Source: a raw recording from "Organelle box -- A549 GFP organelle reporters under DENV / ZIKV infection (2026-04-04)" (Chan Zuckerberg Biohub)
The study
Live A549 human lung adenocarcinoma cells, each well carrying one GFP-tagged organelle marker, were imaged in 3D every 6 h on a spinning-disk confocal under three conditions: uninfected, Dengue virus or Zika virus. With this marker there is one well per condition; fields of one well may overlap and are not independent replicates.

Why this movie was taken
It is one of 8 fields of the uninfected control well (A4), for comparison with Dengue (A5) and Zika (A6). Left: GFP-tagged PNPLA2, a lipid droplet marker, as a maximum projection that may not span the cells' whole depth, reduced in size and shown at gamma 0.7 with fixed contrast; the brightest parts can saturate. Right: label-free phase of the same field, one plane, reconstructed from brightfield. There are 5 frames, at 0, 6, 12, 18 and 24 h after the first; filming began a few hours after virus was added to the infected wells. Scale 0.352 µm per pixel. Cells can move, divide or detach unseen between frames. Bleaching, drift and focus are uncorrected, and the predicted nucleus and membrane channels are not shown.

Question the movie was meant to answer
Without virus, how do the cells and the PNPLA2 signal look over 24 h, as a baseline for the infected wells?

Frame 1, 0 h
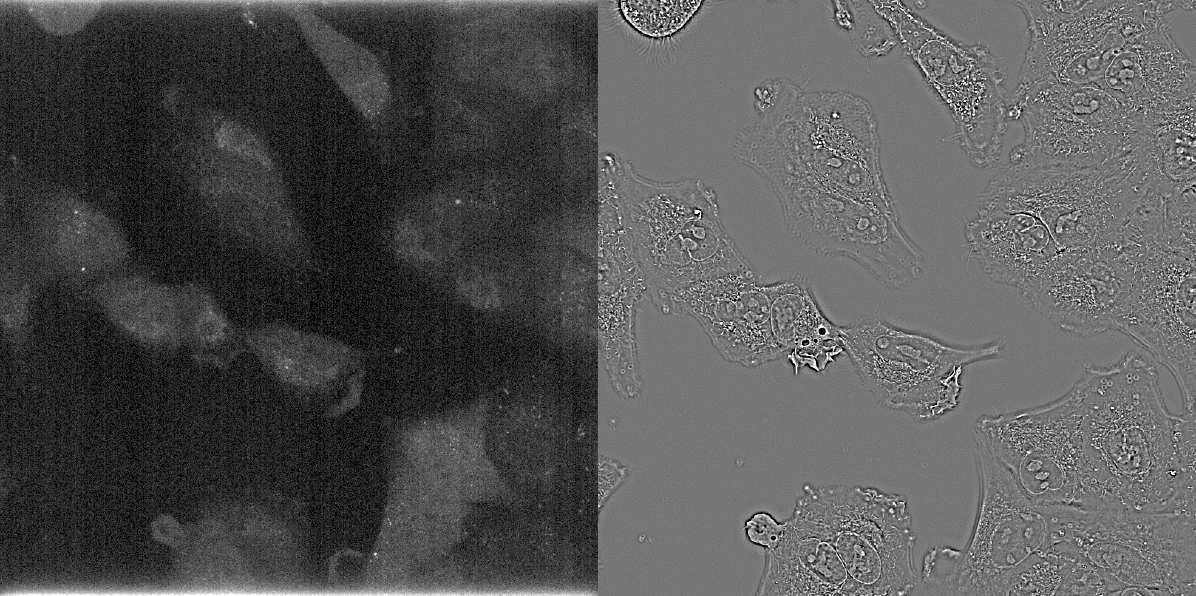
These A549 cells store surplus fatty acids as triglyceride in lipid droplets, and PNPLA2 (ATGL) is the enzyme that begins breaking that store down. From other work, its delivery to droplets depends on GBF1 and COPI (PMC3138737), a cytosolic fraction coexists with the droplet-bound one (PMC11721518), and CGI-58 stimulates it while G0S2 inhibits it (PMC3198459); the freed fatty acids feed mitochondrial oxidation, membrane synthesis and signalling. Dengue virus (PMC3185800) and, in hepatoma cells, Zika virus (PMC9667116) deplete droplets by lipophagy, a lysosomal route separate from PNPLA2, so this uninfected well shows the enzyme and cells before any such competing demand.

At the start, most PNPLA2 appears dispersed: a weak, diffuse signal fills the cell bodies and even a curled edge ruffle, as a largely cytosolic pool would, though autofluorescence may add to it. In one well-spread cell it is stronger over the granular, organelle-rich cap beside the nucleus, so part may be on the ER or other membranes. Only scattered small puncta stand out, probably enzyme on droplets, but signal this faint could hide others. Cells differ in brightness, through expression level or thickness.

The cells look healthy and adherent, spread in islands with open space over more than a third of the field, with clear nuclei and nucleoli, granular cytoplasm and ruffling margins. One rounded cell at the field's edge, fringed by fine retraction fibres, may be entering mitosis or detaching; a single frame cannot say which.

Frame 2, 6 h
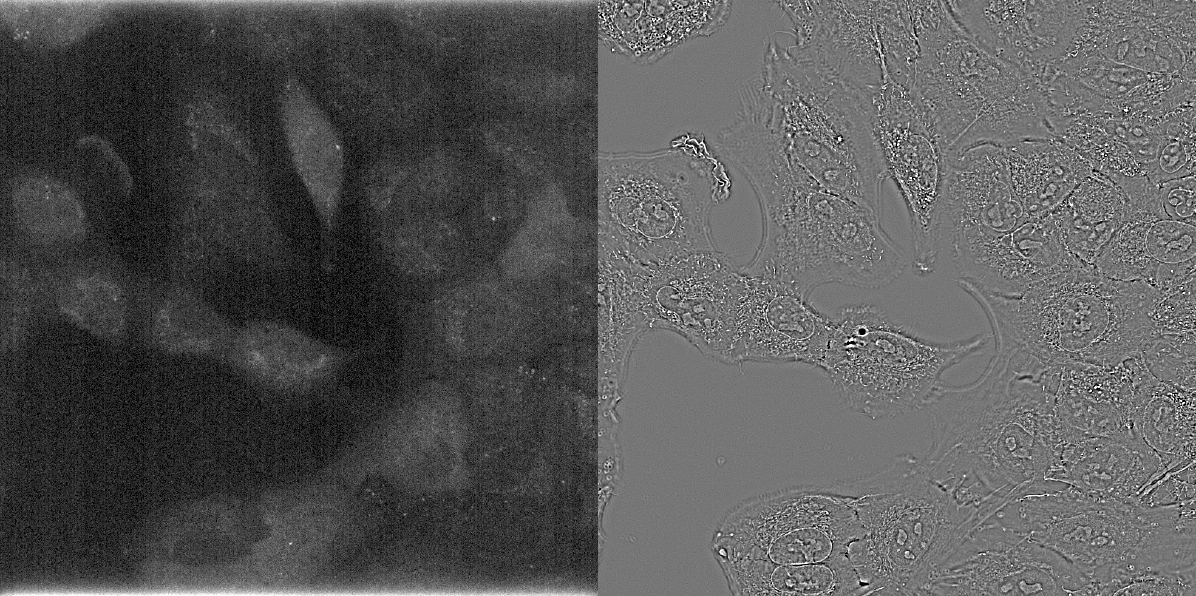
Over these six hours the cells migrated and spread into the open space, while PNPLA2 stayed mostly dispersed. Cell cover rose from a little over 60% to nearly 80% of the field, so the sheet and islands now nearly meet, with broad, thin lamellae extended into the remaining gap; a spindle-shaped cell has moved deeper into the field and lies between them. Actin-driven protrusion probably powers this. More nuclei are packed into the sheet, through division, immigration or both.

Ruffling has shifted between cells: the chained cells have lost their large ruffles, while a spread cell beside them has a prominent one. PNPLA2 signal fills that ruffle too, again suggesting a soluble pool. The few puncta, including a loose cluster in the sheet, could be enzyme on droplets, but they are too sparse and faint to show changed lipolysis.

Where the rounded cell was, flattened, granular cytoplasm now holds two nuclei side by side with a boundary line between them. If this is the same cell, the rounding was probably mitosis, and the daughters have re-spread while still touching; the division itself fell between frames, and the field's edge cuts off part of them.

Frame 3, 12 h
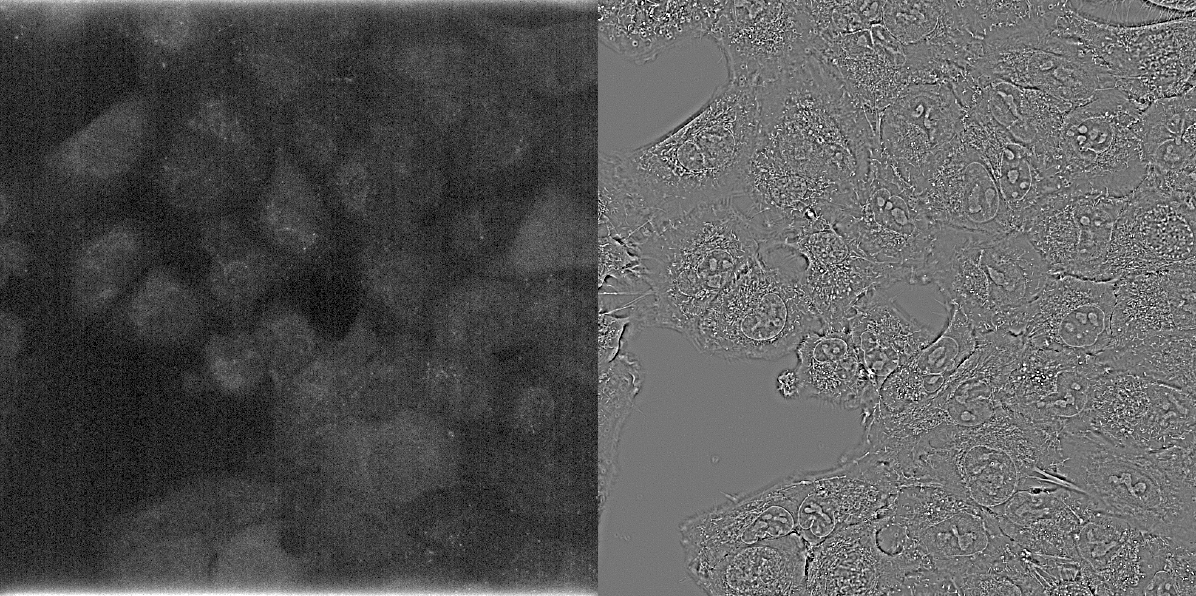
The islands have joined into a nearly continuous epithelial sheet covering almost 90% of the field, as A549 cells advanced and crowded into the space between them, and cells are preparing to divide within it. The former chain now merges with the neighbouring island and the main sheet, leaving two small enclosed gaps and two larger open areas. One PNPLA2-bright cell in the sheet has a nucleus filled with separate grains, many lining its rim, and no distinct nucleoli, as in prophase when chromosomes condense. A newly rounded cell at the field's edge is tethered to its surroundings by fine retraction fibres, which fits mitotic rounding. So division probably adds to the crowding, alongside immigration, although no chromosome separation is visible. The large ruffle is gone, perhaps because new contacts damped protrusion there.

PNPLA2 remains faint and mostly dispersed, with arcs around some nuclei that could be ER-associated enzyme or simply thicker cytoplasm. What is probably the former spindle cell is now wedged among neighbours and dimmer, with a few puncta; flattening is a likelier reason than bleaching, because the bright cell and the field as a whole have hardly dimmed. One cell in the sheet holds a small punctum cluster, but nothing shows a general change in droplet recruitment.

A small, rough patch about 7 to 10 µm across sits at the tip of a thin lamella and contains faint PNPLA2 signal. It resembles the small folded patch at a lamella tip at 0 h, so a ruffle or local blebbing is more likely than a dying cell.

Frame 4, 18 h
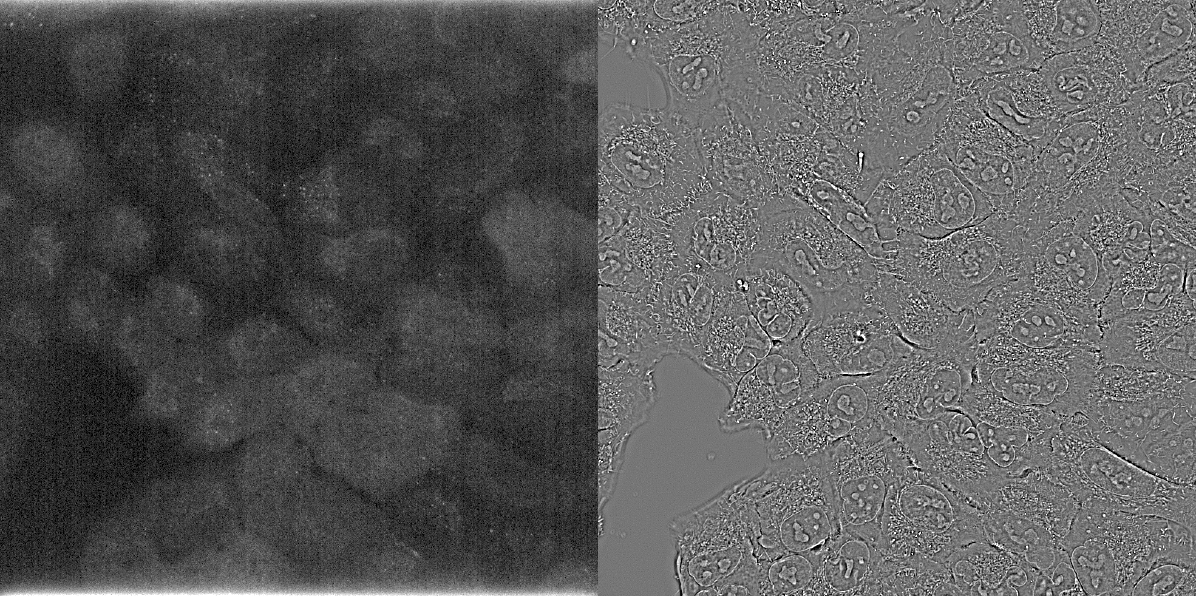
The A549 sheet is still closing its open space, by movement and probably by division. Both small enclosed gaps have sealed, and cells along the margins of the two larger free areas have advanced, leaving about half of one and a third of the other within view. More nuclei now sit in the former gap region, so spreading alone is unlikely to account for the closure. Where the PNPLA2-bright cell had a prophase-like nucleus, two adjoining bright cells now lie with nucleoli restored and nuclei curved around granular cytoplasm. They are probably its daughters, each inheriting the diffuse enzyme, though the field's edge and the six-hour interval leave this unproven.

PNPLA2 is still mainly diffuse, but a few cells, including two neighbours inside the sheet, now hold clusters of fine puncta clearer and denser than those at 12 h. These could be enzyme on small lipid droplets, and crowding or changing nutrient supply might favour droplet storage or turnover. The rest of the field shows little change in puncta, so this is cell-to-cell variation, though changed focus could also reveal them, and puncta alone do not report lipase activity.

The rough patch is no longer at the edge, as expected if it was a ruffle that folded back; compact dense bodies in the sheet nearby cannot be traced to it. Most cells remain flat and intact, with distinct nucleoli.

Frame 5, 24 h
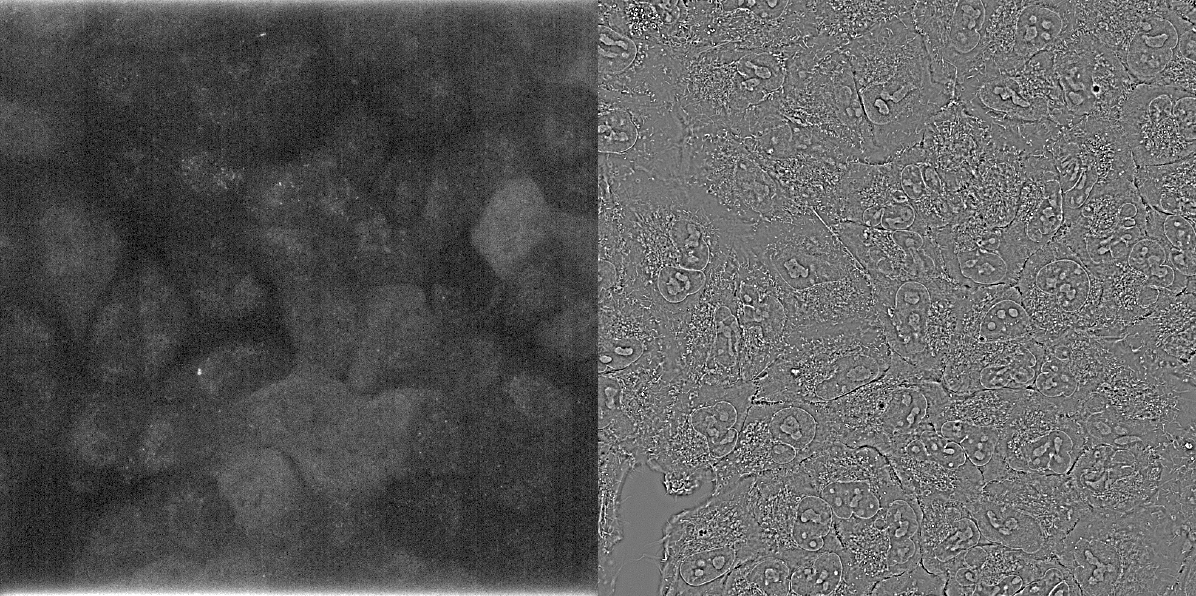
The A549 cells have almost completed their sheet by 24 h, covering about 99% of the field. Cells beside the lower open area have advanced into it, leaving only a small pocket, and the upper one appears covered, partly by smooth, thin cytoplasm that is probably lamella. Nuclei number roughly 60, against about 25 at the start, while the covered area grew only about 1.6-fold, so the cells are packed more densely, not just spread. Many nuclei are indented or lobed, curving around the granular cytoplasm, and some have a small separate nuclear body beside them. Crowding, recent division or faulty chromosome segregation could each produce this; it belongs to the uninfected state and should not be taken for viral damage. Most cells look flat and intact. A rough, folded lobe at the pocket's edge is probably another ruffle, or a blebbing margin.

PNPLA2 remains mostly diffuse and uneven between cells; one bright cell now looks more compact and brighter, so greater thickness may contribute to its signal. Punctum clusters persist in a few neighbouring cells, making a passing focus effect less likely, though they need not be the same cells. A new, much brighter paired spot coincides with a refractile body, perhaps enzyme on lipid droplets or autofluorescent material. A similar body at 18 h, possibly in the same cell, carried no such signal.

The uninfected baseline is therefore gap closure and crowding, with faint, dispersed PNPLA2 and sparse, cell-specific puncta. Neither lipid content nor lipolysis rate can be read from it.

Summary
PNPLA2 (ATGL) begins triglyceride breakdown; in other work a cytosolic fraction coexists with the droplet-bound enzyme (PMC11721518). In these uninfected A549 cells, its signal was mainly faint and diffuse throughout, consistent with a mostly dispersed pool, though autofluorescence may contribute. At 0 h, the cells formed islands covering a little over 60% of the field, with scattered puncta. By 6 h, they had extended broad lamellae, probably actin-driven, one ruffle contained diffuse signal, and two adjacent nuclei lay where a cell had been rounded. By 12 h, the islands had merged into a nearly continuous sheet; one bright cell had a prophase-like nucleus and another cell had rounded. By 18 h, the small gaps were sealed and two bright cells, probably daughters, lay where the prophase-like cell had been. At 24 h, cells covered about 99% of the field, with roughly 60 nuclei against about 25 at the start, many of them lobed. Spreading, immigration and division probably all contributed; no chromosome separation was caught. Clusters of fine puncta became clearer in a few cells at 18 and 24 h, possibly enzyme on droplets. Most cells stayed flat and intact throughout.

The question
Partly answered. Without virus, the cells remained largely healthy-looking, probably divided and closed their sheet (0 to 24 h), while PNPLA2 stayed faint, dispersed and uneven between cells. Typical cell signal above the empty background changed little, so no net dimming is evident, although bleaching could be offset by thicker, crowded cells. Sparse puncta were present from the start and their number across the field changed little; denser clusters appeared in a few cells at 18 and 24 h. Crowding and lobed nuclei are part of the baseline, and infected wells should be compared at matched time and density. The weak signal, possible focus change and limited projection prevent a reliable droplet count. Neither lipid stores nor lipolysis can be measured here. This is one field of one well, so variation between wells is unknown, and the movie alone shows no viral effect.

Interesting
1. Denser clusters of puncta accompany crowding at 18 and 24 h, in neighbouring cells, without a clear rise across the field. Density or nutrient depletion might favour droplet recruitment, or related cells might share a state. Low confidence: focus and cell identity are uncertain. Test by varying density and medium separately, with a neutral-lipid dye, CGI-58 staining and lineage tracking.

2. Dark, round bodies up to about 2.3 µm across lie beside the ruffle of a chained cell at 0 h, and one of similar size is in a chained cell at 6 h. PNPLA2 signal is low inside the largest body at each time and forms no clear bright rim, so they could be macropinosomes or vacuoles, or large droplets that have not recruited the enzyme. The bodies are clear, but their identity is a guess. Test with fluorescent dextran uptake, a neutral-lipid dye and frequent imaging.

3. A diffusely bright cell keeps a similar place and similar brightness from 6 to 12 h, has a prophase-like nucleus at 12 h, and is followed by two bright neighbours at 18 h. High PNPLA2 may therefore be inherited through division. Thickness could explain the more compact, brighter cell at 24 h. Moderate confidence in division, low in lineage. Test with continuous tracking, a nuclear marker, a cytosolic volume marker and full-depth quantification.

